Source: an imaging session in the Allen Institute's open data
# A motor cortex neuron that kept fetching water the mouse no longer took

For 28 minutes, one neuron in a mouse's motor cortex controlled a water spout. The brighter its calcium signal, the faster the spout slid towards her mouth. It brought the spout in on 148 of 155 trials, even as the task was made more than three times harder. By the score, the mouse had mastered the cell.

The cell's activity suggests something less deliberate. It was brightest just after the spout had arrived. The part of its response that grew most came after the water, when it could no longer move anything. And in the last six minutes it went on delivering the spout while the mouse left half of the deliveries untouched. This neuron looks like a member of a circuit concerned with approaching and taking a drink, whose ordinary activity, helped by a slow rise in background brightness, was enough to run the machine.

## The circuit and the task

The upper layers of motor cortex combine sensory input with signals about coming movements and their outcomes. A brain-computer interface tests how freely this network can be adjusted, because the experimenter decides which cell matters. In other mice on this type of task, the chosen or "conditioned" neuron became more active within tens of trials, more so than most of its neighbours, and drove the spout in brief bursts (Daie and colleagues, 2026, bioRxiv preprint).

Here, 21 hand-picked cells were followed 150 µm deep in primary motor cortex, in upper layer 2/3. The mouse was a four-month-old female, five days into water restriction and so probably early in training. Her records do not say which cell class carried the calcium indicator, so the cells could be excitatory or inhibitory.

A tone began each trial, and the conditioned neuron had 10 seconds to move the spout 7 mm. A lick within two seconds of arrival released water. After a pause, and once the neuron had briefly fallen quiet, the spout withdrew for the next trial. The signal driving the spout tracked this one cell and no other.

Activity below is given as a percentage above each cell's floor, the low level to which its fluorescence returned over the surrounding minute or two. Changes are in percentage points. Measurements describe this one session in one mouse. The mechanisms offered are interpretations.

## 1. The neuron kept up by being brighter all the time

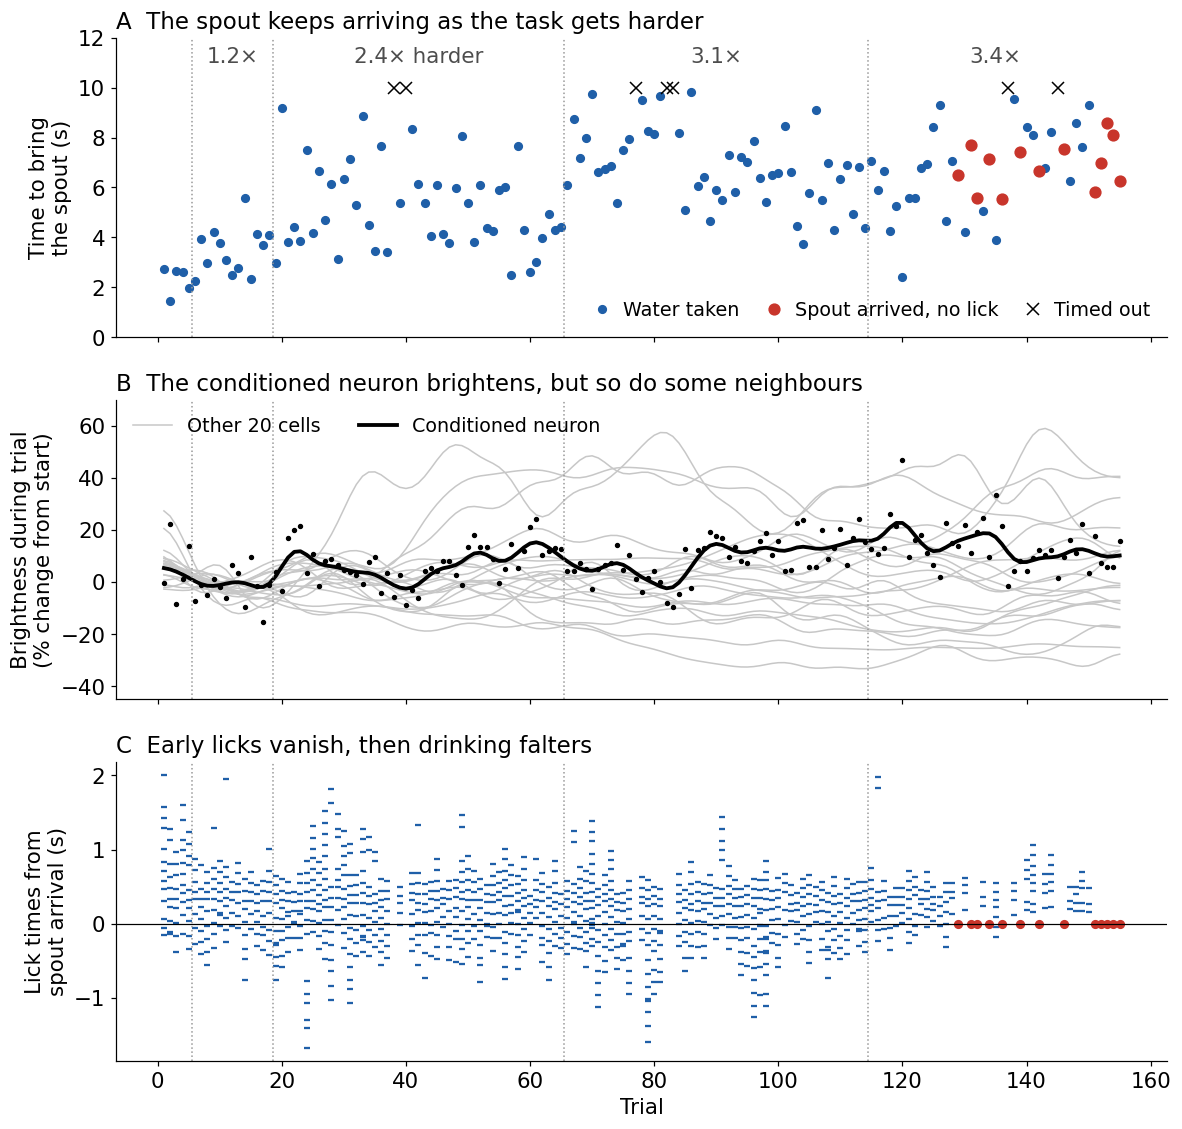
The experimenter slowed the spout in four steps, until a delivery took 3.4 times as much above-threshold activity as at the start. Median travel time lengthened from 2.9 seconds in the first 18 trials to 7.4 seconds in the last 27, but the spout still arrived on 39 of the 41 trials at the hardest setting.

The early successes required nothing special, because the threshold for moving the spout lay just below the neuron's average resting brightness. Its activity during a rest period before the task would have won every trial at the second-easiest setting. At the hardest setting, that resting activity would have won none, and activity from the first 18 trials about 40%. So the later success did depend on a stronger signal.

That extra signal was a general lift. Between the first 40 trials and trials 89–128, the neuron's brightness during trials rose by 13 points. Its floor rose about as much, and its average activity above the floor did not change. The climb was uneven. Around trial 87, shortly after three failures, the cell brightened by 11% and travel time fell from 8.1 to 6.4 seconds at unchanged difficulty. This was mostly a recovery from the dim spell that had caused those failures, and it left the cell only 2% brighter than in trials 49–65. Most other cells showed a step as large at some point.

A sustained increase in excitatory drive would produce a general lift. But the evidence for targeted learning is weak. While the conditioned neuron gained its 13 points, the other cells changed by anywhere from −36 to +31, and four gained more than it did. The rig tracked a sideways creep of the tissue of about 7 µm, but slow changes in focus or in the indicator could still brighten some cells and dim others. The rise cannot be separated from such drift.

## 2. Its strongest activity fell outside the trial

A neuron under skilled control should be most active when activity pays. This one was 6% brighter outside the periods when it controlled the spout than inside them, an excess that came entirely from the three seconds after each approach ended. It answered the tone with a small blip, from 18% to 25% above floor, then sagged to 13% over the next two seconds.

Replaying the same recording from random starting moments does as well as starting at the tone. Such imaginary trials yield about 148 deliveries, the number she actually achieved. They are even slightly faster, at a median of 5.4 seconds against 6.0, an advantage they lose when those three seconds are left out. Nor was there a decisive final burst. The last second supplied only 28% of the spout's travel, whereas in the mice of Daie and colleagues it supplied most. The slow settings here left little room for one, however. At the hardest, even the cell's strong activity after a drink would have needed about three seconds to cover the track.

Part of the slow start is built in, since a trial usually waited for the cell to be quiet. The larger reason is probably that the neuron's strongest input comes with drinking, which falls outside the trial. With 95% of trials succeeding, there was little pressure to move that activity earlier.

## 3. The response that grew came after the water

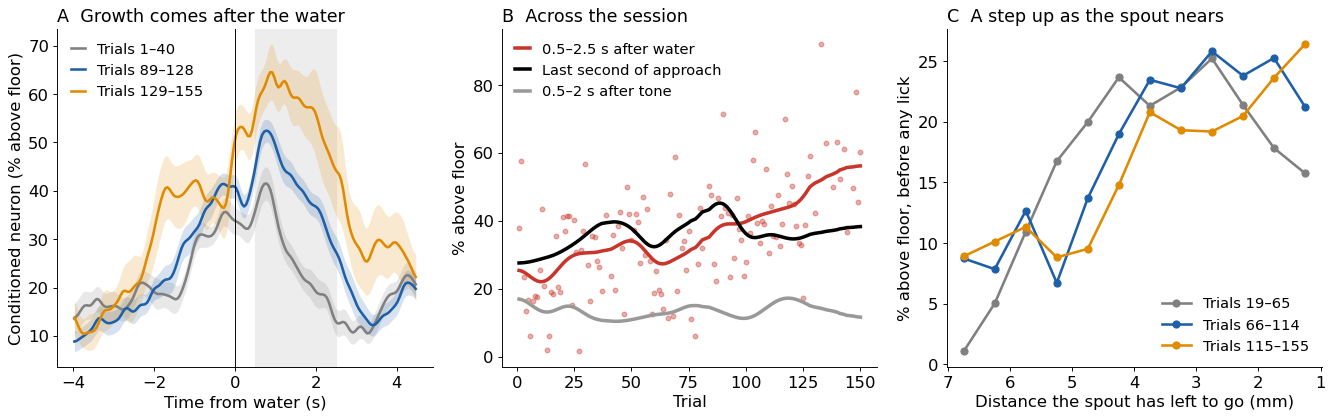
The neuron peaked twice on a rewarded trial, once as the spout arrived and again 0.7–0.9 seconds after the water (panel A). The later activity roughly doubled. From 0.5 to 2.5 seconds after water, the cell averaged 27% above floor in the first 40 trials, 42% in trials 89–128, and 58% on the final dozen drinks.

The useful activity changed much less (panel B). In the last second of the approach, the same three periods gave 32%, 37% and 39%, although on the final drinks the cell reached that level about a second earlier. Shortly after the tone they gave 14%, 15% and 11%.

This growth was particular to the conditioned neuron. Its rank correlation with trial number was 0.52, and no other cell exceeded 0.22, although one neighbour did gain a response on the last few drinks. More licking does not explain it, because licks after arrival fell from 6.5 to 4.5 per drink. The growth remained when movement of the brain was taken into account. A simple improvement in focus should have enlarged the activity before and after water together.

Daie and colleagues also saw conditioned neurons gain activity after reward, and attributed it to lingering activity from the approach. Here it forms a separate, later peak that outgrows the first. It also runs opposite to the habituation of reward responses that Lee and colleagues (2022, eLife) found in motor cortex pyramidal cells over days of conditioning.

One guess is that reward strengthens whichever inputs are active around the time it arrives, including those that come slightly too late to help. Another is that the cell follows some mouth or face movement that becomes more prominent as thirst fades. Practice and water intake rose together, so this session cannot choose between them.

## 4. Before the first lick, a few cells change as the spout approaches

The conditioned neuron did have structure within the trial. It stayed low while the spout was far away and stepped up when roughly 4 to 5 mm remained, well before the tongue made contact (panel C above). It was 12 points more active over the near part of the track than over the far part.

More than half of that difference could arise without the cell sensing the spout at all. Its own activity moves the spout, and the far part of the track coincides with its sag after the tone. Imaginary trials that keep the sag but ignore position gave a difference of 7 to 8 points, and rarely more than 11.

Cells with no control over the spout changed too. One, the "approach cell", rose by 7 points from far to near, though it may simply follow elapsed time. Another, the "dipping cell", fell by 9. It was quieter with the spout near even at the same time after the tone, which makes it the best evidence that this network registers the approach.

These changes developed over the two to three seconds before the mouse acted. In contrast, the cell most strongly tied to licking stayed flat until about a tenth of a second before the tongue touched. The approach cell lost more than half of its activity above floor within 0.3 seconds around that contact. These few cells thus seem to hand over from a slow approach state to a fast licking state.

The approach signal could be whisker contact with the moving apparatus, preparation to lick, or early tongue movements that missed. If it reaches the conditioned neuron, it would close a positive feedback loop: the nearing spout excites the neuron, and the neuron pulls the spout nearer. Testing this guess would require moving the spout independently of the cell.

## 5. Each drink sets off an ordered sequence

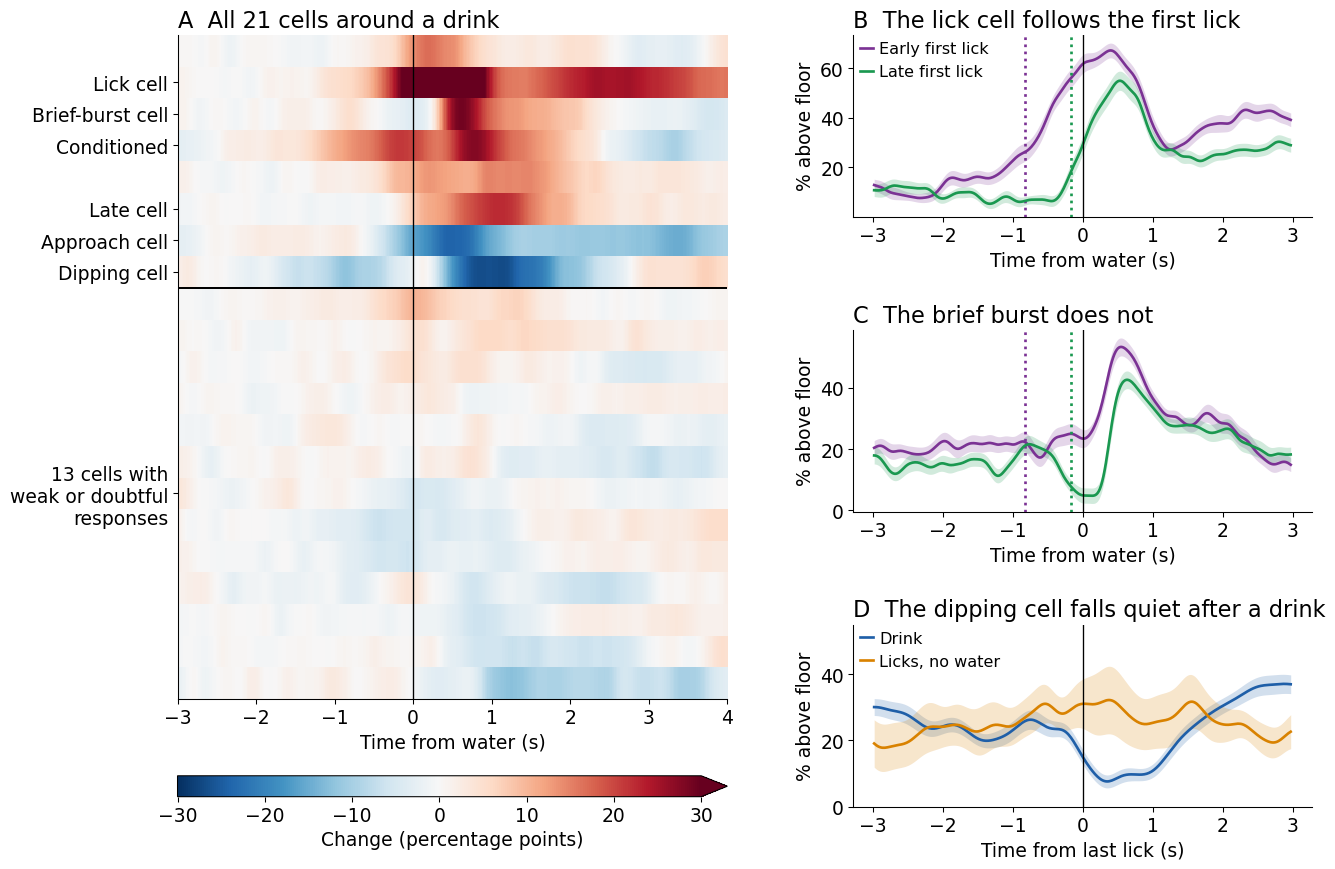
Across the first 123 drinks, 19 of the 21 cells changed in brightness more than they did at randomly shifted times. Many of these changes were small enough to come from movement of the brain, whose estimated sideways effect is subtracted in the figure. Eight cells responded clearly, each by more than 10 points. Six of them brightened and two dimmed.

The strong responses came in a fixed order. The lick cell peaked 0.4 seconds after water, rising by 56 points and responding on 98% of drinks. A second cell gave a burst only 0.7 seconds wide, peaking at 0.6 seconds with a rise of 30 points. The conditioned neuron followed at 0.7 seconds, and a late cell at 1.1 seconds with 23 points. The order of peaks and troughs across the eight cells repeated between odd and even trials, with a rank correlation of 0.88.

The sequence has two anchors. On some trials the mouse began licking 0.8 seconds before the water, and on others only 0.2 seconds before (dotted lines in panels B and C). The lick cell's rise moved by the full 0.6 seconds. The brief burst moved by only 0.1 seconds. Early activity therefore follows the start of licking, and later activity follows the water or the end of the bout, which typically came half a second after it.

The names are only shorthand. The lick cell rose again two to three seconds after water, when contacts with the spout had mostly ceased. The brief-burst cell responded just as strongly at the end of bouts that brought no water. The likeliest reading is that these cells follow successive parts of an action, such as reaching with the tongue, lapping, stopping and swallowing, through motor commands or touch from the mouth.

The tissue shifted about 4 µm sideways during each drink, and perhaps as much in depth, and the rig's tracking followed up to a second late. That alone could change a cell's brightness by 10 to 15 points, once as licking started and again after it stopped. The eight clear responses were too large for this, had the opposite sign, or came from cells that such shifts barely affected. Glow from surrounding fibres is also a poor explanation for responses with such different signs and timings.

## 6. One steadily active cell falls quiet after the water

The dipping cell stood 32% above its floor two to three seconds before the water, so it was probably firing steadily while the mouse waited. It declined as the spout neared, then dropped sharply from about 0.3 seconds after the water. At one second it was only 5% above floor, and by three seconds it had recovered.

Licking alone did not reliably reproduce the dip (panel D above). Just after the last lick of a drink, in the first half of the session, the cell averaged 9% above floor. After 15 bouts of licking without water it averaged 31% (p = 0.04), although those bouts varied widely and mostly fell between trials.

Four other cells dimmed at the same moment, by 7 to 17 points. Half or more of their combined dip arose because the brain had settled back before the tracking did. The remainder, 2 to 10 points, is too uncertain to show that a whole group falls quiet.

Local inhibition during consumption would explain the one deep dip, as would the withdrawal of an input that sustains waiting. Reward is known to recruit VIP interneurons across the cortex, and these cells inhibit other inhibitory neurons (Szadai and colleagues, 2022, eLife). That circuit could quiet some cells while releasing others, including the conditioned neuron. No cell here was identified by type, so this is a guess.

## 7. The neuron kept delivering after the mouse lost interest

The mouse's eagerness faded in stages. Through trial 114 she licked before the spout had finished moving on 106 of 109 rewarded trials, typically 0.37 seconds early. After trial 128 she did so on only one of 12, and otherwise licked 0.12 to 0.25 seconds after it stopped. Anticipation seems to have become reaction, though licks that fell short went unrecorded. Having collected all of the first 123 deliveries, she let 13 of the last 25 go without a lick, including the final five. Satiety is the probable cause, though fatigue would look similar.

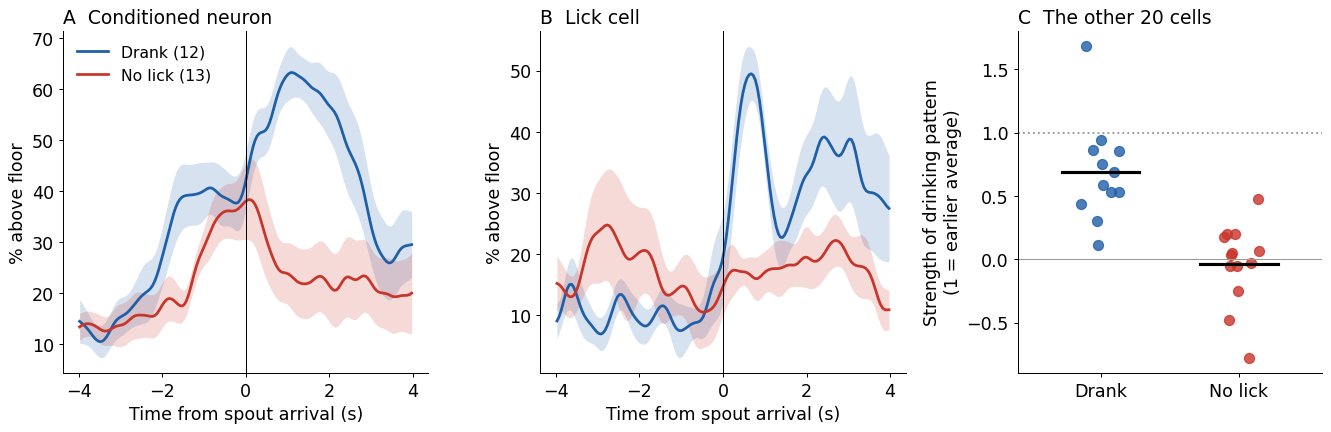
The ignored and accepted deliveries were largely interleaved, which makes them a natural experiment. The neuron performed about equally well on both. Ignored spouts arrived in a median of 7.0 seconds and accepted ones in 7.9. In the last second of approach the cell stood at 35% and 39% above floor. Neither difference was reliable.

After arrival the two kinds of trial parted. The conditioned neuron climbed to 58% when the mouse drank and fell to 23% when she did not (p = 0.002). Its late peak is therefore more than the fading tail of the activity that moved the spout. The lick cell barely responded to an ignored spout. In the other 20 cells, the drinking pattern reached 0.69 of its earlier strength on accepted trials and −0.03, effectively nothing, on ignored ones (p = 0.0001).

Success at the task was thus not enough to trigger the sequence. The mouse had to act. Water itself may not be essential either: on the two earlier trials that timed out while she licked at the spout, the pattern appeared at full strength, although dry bouts in general evoked only about a quarter of it.

There were only hints of her choice beforehand. The conditioned neuron rose by 22 points from the far to the near part of the track on accepted trials, but by only 2 on ignored ones (p = 0.1), as would be expected if that rise reflects preparing to drink. The other cells were more active after the tone on ignored trials (17% against 12%). With 25 trials and many comparisons, either could be chance. No pupil, eye or body measurements were available, so arousal and posture remain possible contributors here and throughout.

## What this circuit appears to do

Cells in this patch of layer 2/3 track the stages of getting a drink. A few change as the spout nears, another takes over at the first lick, and several brighten as the bout ends while one falls quiet. The conditioned neuron takes part in both the approach and the aftermath.

Its ongoing activity was enough to keep the spout arriving even when the mouse no longer took the water. Its clearest change over the session came in a part of the trial that earned nothing. A neuron can therefore score 95% on a brain-computer interface while offering little evidence that the animal has learned to command it.

